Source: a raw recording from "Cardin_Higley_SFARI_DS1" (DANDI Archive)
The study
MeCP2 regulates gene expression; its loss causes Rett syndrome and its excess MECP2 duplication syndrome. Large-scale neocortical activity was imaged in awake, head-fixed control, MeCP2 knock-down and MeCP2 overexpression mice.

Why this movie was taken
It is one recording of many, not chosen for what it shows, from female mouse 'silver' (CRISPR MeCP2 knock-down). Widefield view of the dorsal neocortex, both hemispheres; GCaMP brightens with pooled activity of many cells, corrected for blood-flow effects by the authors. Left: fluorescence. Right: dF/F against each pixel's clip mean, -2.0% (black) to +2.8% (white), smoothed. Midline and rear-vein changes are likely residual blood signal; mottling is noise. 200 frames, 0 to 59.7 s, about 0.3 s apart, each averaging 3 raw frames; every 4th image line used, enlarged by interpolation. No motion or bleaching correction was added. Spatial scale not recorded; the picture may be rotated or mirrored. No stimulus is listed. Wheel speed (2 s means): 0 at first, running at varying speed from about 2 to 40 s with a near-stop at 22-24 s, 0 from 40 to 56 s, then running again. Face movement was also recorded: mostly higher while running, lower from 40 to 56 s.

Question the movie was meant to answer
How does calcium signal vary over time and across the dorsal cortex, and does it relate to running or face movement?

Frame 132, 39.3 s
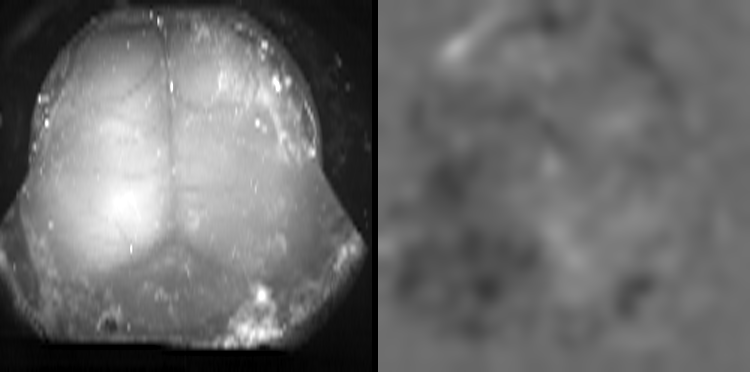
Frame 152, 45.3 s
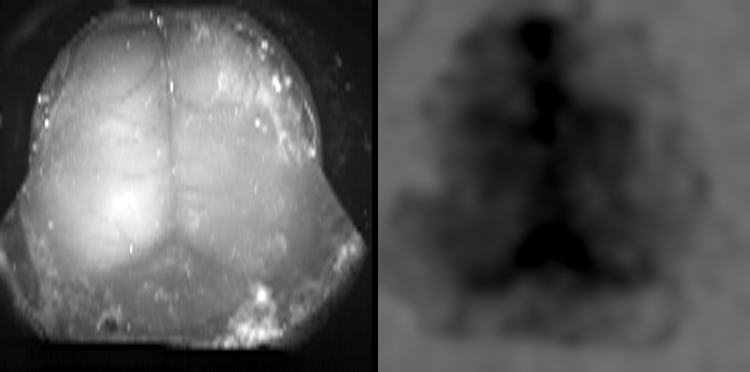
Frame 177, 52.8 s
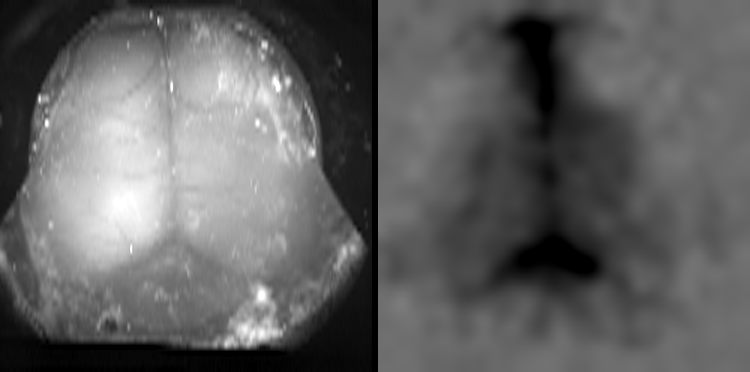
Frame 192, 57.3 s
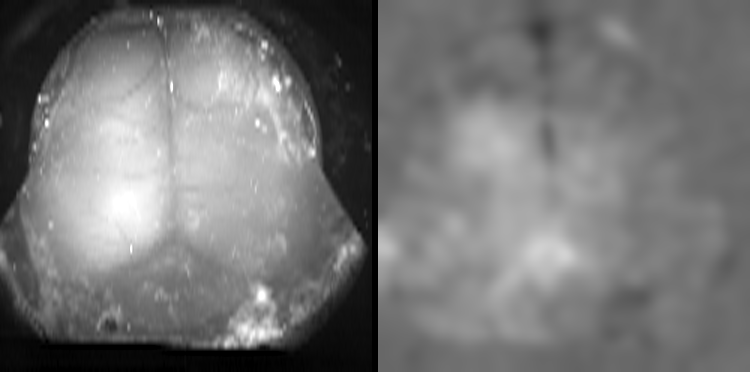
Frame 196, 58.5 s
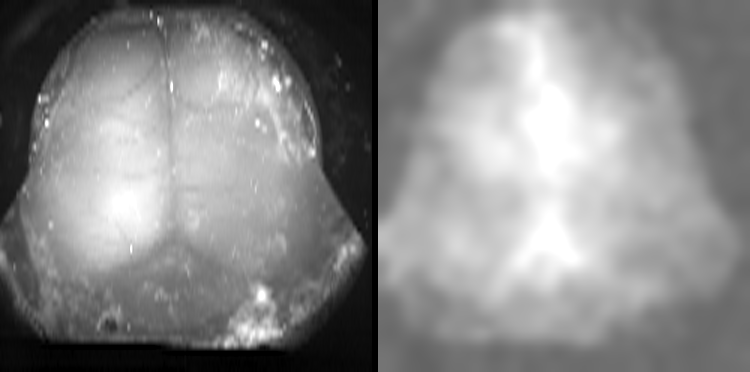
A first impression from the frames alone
One bilateral front-central module is lowest at rest and highest at running onset. Seen: the two areas stand out as low at 40.8 and 44.1 s and are low again at 45.9 and 54.3 s, then become the brightest off-vessel cortex at 58.5 to 59.7 s. The 44.1 s low is clear when the rear junction is near baseline, so spread of venous signal is a poor explanation. Known: arousal usually shifts widefield signal broadly. Inference: this module has unusually high gain for movement or neuromodulation, or is actively suppressed when the mouse holds still. It was also briefly low during running (32.7 s), so rest is not strictly required.

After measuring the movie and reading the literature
Limb cortex follows running; a known pattern
In head-fixed mice, a matched pair of patches, probably the cortex that senses and moves the limbs, dims when the mouse stops and brightens most, away from the main veins, when it runs, as others have already shown.

When a head-fixed mouse runs, its limbs work and its arousal rises, so limb cortex should swing more than the rest of the dorsal cortex. That is what this movie shows.

What could not be tested comes first. There is no calcium-insensitive channel, atlas or silencing. The nearest substitute, regressing out the sinuses, largely went against a clean separation: the module site stayed positive in 34 of 36 tests but ranked in its hemisphere's top decile in only 11. That regression also removes genuine shared activity, so the calcium share of the amplitude is unknown.

The observation itself holds. The paired front-central areas were the lowest of the boxed off-sinus regions in the named rest frames (about -1.0% at 40.8 and 44.1 s, -1.7% at 45.9 s, -1.5% at 54.3 s) and the highest at running onset (+2.4%, against +1.8% posterior and +1.2% anterior). The undamped fluorescence panel agrees. Choosing the peak in one hemisphere and testing its mirror in a held-out transition gave a top-decile value in 32 of 36 tests. The module changed more than both control regions in 18 of 18 usable transitions across 6 movies and 5 mice, two of them controls. It is therefore not special to this clip or to MeCP2 knock-down.

Two readings need trimming. "Lowest at rest" and "highest at onset" are largely one fact: a single gain of 1.65 on the surround explains 95% of the trace. Higher gain is supported; a separate mechanism is not. Active suppression is not established: after stopping, the module fell below settled rest in 3 of 7 stops and not in the main movie. A negative post-stop residual in 7 of 7 knock-down stops is the loose end, and limb input ending before arousal fades would explain it.

The blood-flow argument is weaker than stated. At 44.1 s the rear junction was near baseline but the front sinus was at -1.08%, and in mouse silver the peak hugs the midline. Against sinus spread, anterior cortex beside that dark sinus was near baseline, the pair was low at 40.8 s while the rear junction was bright, and in mice 11, 01 and 424 the peak lies well off the midline. The limb-cortex name is inferred from position.

This is known biology. Widefield calcium imaging has shown forepaw and hindpaw cortex strongly active in spontaneous running (PMC10592480), and a limb sensorimotor region was the one significantly positively correlated with running (PMC5883328). All that is left is its presence in these knock-down mice, with no group difference shown. The dataset's own paper was not found.

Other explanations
1. Residual haemodynamics, local to active limb cortex or spread from the sinus: about 17% as main cause. For: zero-lag front-sinus r = 0.92 (main); 11 of 36 after sinus regression; peak hugging the midline in silver. Against: low pair with rear junction bright (40.8 s) or near zero (44.1 s); anterior boxes beside the dark front sinus near baseline at 44.1 s; off-midline peaks in mice 11, 01 and 424.
2. Active suppression at rest: about 3%. For: after stops the module was below settled rest in 3 of 7 (by 0.13, 0.71 and 1.24), and module-surround contrast was more negative in 6 of 7, but by more than 0.1 in only 3. Against: 4 of 7 stops showed no undershoot, including the main movie (-1.16 vs -1.19).
3. Whole-cortex arousal with no regional component: about 1%. Against: gain above 1 in 6 of 6 movies.
4. Display damping or clipping: under 1%; the undamped panel agrees, r = 1.00.
5. MeCP2 knock-down effect: about 1%; seen in both controls opened. Amplitude between groups untested (2 controls).

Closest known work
Nearest: PMC10592480 (Shahsavarani 2023, passages opened): widefield calcium in awake mice; sensory forepaw and hindpaw regions show strong increases during spontaneous locomotion, and Fig. 5C is described as averaging regional signals over onsets and offsets. Same: region, behaviour, rise with running. Differs: red-shifted indicator, simultaneous haemodynamics, no MeCP2. Left as new: only that it appears in MeCP2 knock-down mice, with no group difference shown.
PMC5883328 (Shimaoka 2018, passages opened): limb sensorimotor ROI was the only region significantly positively correlated with running across mice (p = 0.00029, n = 17). Differs: voltage indicator; response biphasic.
PMC10120783 (preprint, passages opened): widefield GCaMP6f; widespread rise at spontaneous starting, S1 nodes most activated versus rest in steady walk. Differs: M2 emphasis, and at spontaneous stopping activation was maintained rather than dropping.
PMC11931294 (passages opened): locomotion lowers haemoglobin early in large draining veins; relevant to the vessel confound.
Figures were not viewed.

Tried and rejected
- Sinus regression, with and without rear tissue and lags: weakens the effect strongly and cannot separate arousal from blood.
- Lag of module vs sinus: zero in five movies at 0.3 s sampling; mouse 113 shows the sinus 0.3-0.6 s later. Not decisive.
- Wheel vs face: contrast loads more on the wheel in the main movie (0.30 vs 0.13) but about equally in rec_16170890 (0.22 vs 0.21), and with opposite signs in control 424. Both are 2 s means and collinear.
- Excerpting and averaging: each clip is a chosen 60 s and dF/F is against the clip mean, so 'low' and 'high' are relative, not absolute; this cannot create the spatial pattern, which repeats in 6 clips. The 0.3 s averaging and 5 px smoothing can blur sinus signal sideways and hide short lags. No motion correction was made, and no motion test was run.
- Corrections to my first draft: the transition count was wrong (14, now recounted as 18 usable), and an undershoot in rec_16170890 at 40 s had been omitted.

